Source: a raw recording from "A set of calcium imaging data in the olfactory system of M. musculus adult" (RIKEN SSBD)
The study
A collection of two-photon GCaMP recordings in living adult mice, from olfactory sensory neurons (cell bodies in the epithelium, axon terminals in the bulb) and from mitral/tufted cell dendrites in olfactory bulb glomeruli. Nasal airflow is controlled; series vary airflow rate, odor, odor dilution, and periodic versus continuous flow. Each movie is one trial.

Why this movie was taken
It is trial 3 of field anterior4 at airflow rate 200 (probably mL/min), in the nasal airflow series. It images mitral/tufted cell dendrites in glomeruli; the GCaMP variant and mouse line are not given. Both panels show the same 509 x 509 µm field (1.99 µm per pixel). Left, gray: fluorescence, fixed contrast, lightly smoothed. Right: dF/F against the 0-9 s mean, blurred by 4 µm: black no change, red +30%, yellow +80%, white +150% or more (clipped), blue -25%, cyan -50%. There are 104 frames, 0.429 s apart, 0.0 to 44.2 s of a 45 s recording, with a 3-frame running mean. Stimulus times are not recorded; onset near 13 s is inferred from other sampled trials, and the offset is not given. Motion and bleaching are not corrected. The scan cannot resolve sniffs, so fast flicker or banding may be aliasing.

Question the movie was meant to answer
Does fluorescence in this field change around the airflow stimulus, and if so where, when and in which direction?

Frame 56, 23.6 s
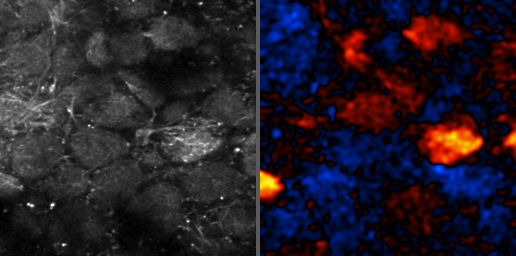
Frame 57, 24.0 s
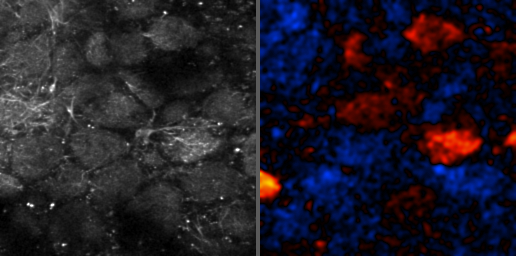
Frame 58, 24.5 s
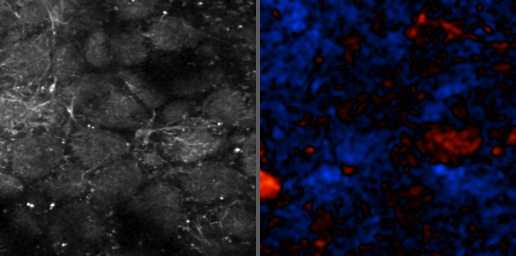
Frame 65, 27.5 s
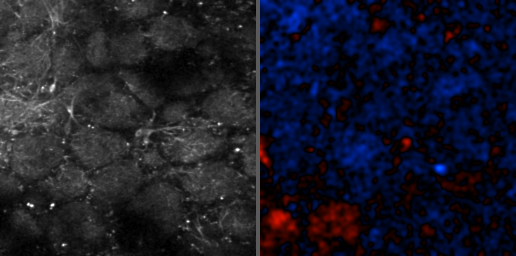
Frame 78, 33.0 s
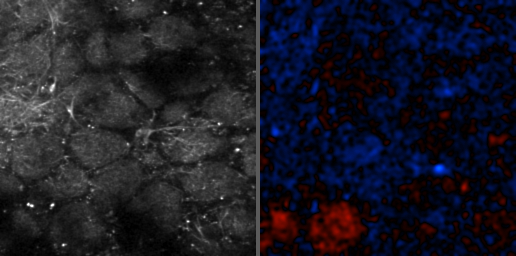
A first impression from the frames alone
Two glomeruli suppressed during the response gain calcium as shared drive ends and stay raised for about 15 s. Frames: both tufts are below their means during the response. They cross them near 24.5-24.9 s as the driven tufts empty, reach about 15-20%, and the larger stays raised to about 41.6 s with a glomerular outline. The notes report the same rise and fade in another trial of this field. Knowledge: release from inhibition or rebound usually lasts well under several seconds, and the driven tufts here empty in about 2 s, so GCaMP kinetics cannot hold this plateau. Inference: slow synaptic or neuromodulatory disinhibition, returning tonic sensory input that overshoots, or altered breathing after the stimulus. The two have different time courses (fast at the edge, slow in the larger), so they may be separate units. Their dim baseline magnifies dF/F.

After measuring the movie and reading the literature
Two silenced smell units overshoot after airflow ends
In one part of a mouse's smell centre, 2 of 23 measured input units that go quiet during a puff of air become more active than before once the other units switch off, and stay raised for about 10 to 20 seconds, in both trials examined.

Most glomeruli in this field of mouse olfactory bulb light up when airflow starts near 13 s, and the strongest stay lit until about 24 s. Of 23 glomeruli measured, 9 instead sink below resting brightness later in the stimulus in both trials. Two of those 9, dim units at the lower left, then climb past their resting level as the driven tufts empty and remain raised for 10-20 s. The other 7 do not do so reliably.

The decisive tests of cause could not be run: stimulus duration is fixed, and there is no no-flow trial, input imaging or breathing trace. Whether the rise is tied to offset or to a fixed delay after onset is therefore unknown.

What is seen is solid. On the displayed scale the large unit goes from -8% to about +11% and the edge unit from -12% to about +14%, against resting scatter of 1-2%. Both cross baseline at 24.5-24.9 s; two driven tufts are half down at 24.0-24.5 s. The rise fills the large glomerulus and stops near its border. Movement is too small, the brightest nearby puncta are steady and the rest of the field drifts down, although one small punctum brightened by 17%. The running mean and display scaling cannot create a long plateau, though the dim baseline enlarges percentages.

Trial 4, the only other movie, shows the same two units doing the same at the same time. It also removes the first reader's fast-versus-slow distinction: both peak at 30.5 s there. The large unit is also briefly raised at onset in the main trial.

Against a tidy rebound story: strongly suppressed units often fail to overshoot, and without the two units the link between suppression and overshoot is weak (n = 7, p 0.07 and 0.25). Three small units also rise 9-13% late in the main trial only, so smaller unlocked rises occur.

Mechanism is inference. Published two-colour imaging found mitral/tufted suppression usually accompanied by less glutamate, favouring sensory drive that falls and then overshoots. Slow release from inhibition, clearing odor or humidity, and altered breathing remain possible.

The nearest paper opened reports transient OFF responses in juxtaglomerular neurons; rebound within about a second is expected in tufted cells. Left as new is the long, whole-glomerulus plateau after airflow, in two glomeruli of one field. The probable source, Iwata et al. 2017, could not be opened and may show it. I rate this a new case of a known kind.

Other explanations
1. Slow release from inhibition within the bulb (the reader's preferred idea): for - the crossing coincides with the emptying of driven neighbours; against - 10-20 s is long for rebound and 7 of 9 suppressed glomeruli do not overshoot in both trials. Untested directly. About 26%.
2. Late direct response to residual stimulus or clearing odor (mechanical, humidity or contaminant in the air line): for - receptor-specific sensitivity could pick out 2 of 23 units, and clearance transients after odor are described (PMC6597857); against - both units are below baseline during flow itself. About 14%.
3. Changed breathing after the stimulus: for - sniff bursts at odor offset create apparent responses in awake mice (PMC3610170); against - the field median falls about 5% while two units rise, in 2 of 2 trials. Breathing and anesthesia are not stated in the record. About 8%.
4. Spontaneous slow fluctuation: for - three small ROIs rise 9-13% late in one trial only, and x66,y180 wanders by about 10% at rest; against - same two units, same time, twice, at 4 to 9 times their largest pre-onset 5 s excursion. About 5%, limited by a baseline of only 13 s per trial.
5. Motion, focus, bleaching or dim-baseline scaling: for - both units are dim (F0 0.045-0.080), which enlarges dF/F, and one small punctum brightened; against - equally dim tissue falls, shifts are too small, the two brightest puncta are steady, bleaching has the opposite sign. About 5%.
6. GCaMP decay: wrong sign, since both are below baseline beforehand. Excluded.

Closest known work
Nearest: PMC3578271 (opened passages): OFF and INHIBITED calcium responses in juxtaglomerular neurons, OFF latency tracking stimulus duration. Same: glomerular-layer rise around offset. Differs: cell bodies, odor, described as transient. Left as new: a whole-glomerulus mitral/tufted plateau of 10-20 s after airflow, following suppression, in 2 of 23 glomeruli of one field.
PMC8127944 (opened passages): mitral/tufted glomerular imaging with a 1 s post-stimulus window because inhibition can induce excitatory rebound in tufted cells (citing Cavarretta 2018). Same: rebound expected. Differs: about 1 s.
PMC8059884 (opened passages): mitral/tufted suppression usually accompanied by reduced glutamate. Differs: no overshoot after suppression in the passages read.
PMC11908152 (opened passages): mitral/tufted glomeruli suppressed as excitation rises. Differs: no post-offset rise in passages read.
PMC3610170 (opened passages): apparent offset responses from sniff bursts. Differs: behaviour-driven.
PMC6597857 (opened passages): small transients right after odor attributed to incomplete clearance.
PMC13116878 (opened passages): glomerulus-specific basal activity partly driven by airflow. Differs: no after-response in passages read.
PMC4254087 (abstract only): mitral cells with spontaneous bursts over 100 s. Differs: asynchronous.

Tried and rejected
Lateral drift (at most 0.3 px; simulated 0.5 px effect too small), focus (brightest puncta steady, one small punctum up 17%), bleaching (opposite sign), neuropil or scattered light (dark neighbour falls; sharp border), dim-baseline scaling (other dim regions fall), spontaneous drift (smaller and not repeated), GCaMP decay (wrong sign). Display processing: the 3-frame running mean (1.3 s) blurs timing by about one frame and cannot make a 10-20 s plateau or an overshoot; the gray-panel black level inflates percentages but not sign; normalising to 0-9 s could create a false plateau only if that window were unusually low, yet 9-12.8 s is within 4-5% of it; all 104 frames were used, so excerpting did not make it. Separate fast and slow kinetics were rejected as not repeating. A general 'more suppression, more rebound' rule was narrowed, because it depends largely on the two units. Higher starting brightness of both units in trial 4 is uninterpretable, as one dark region also starts about 20% brighter.

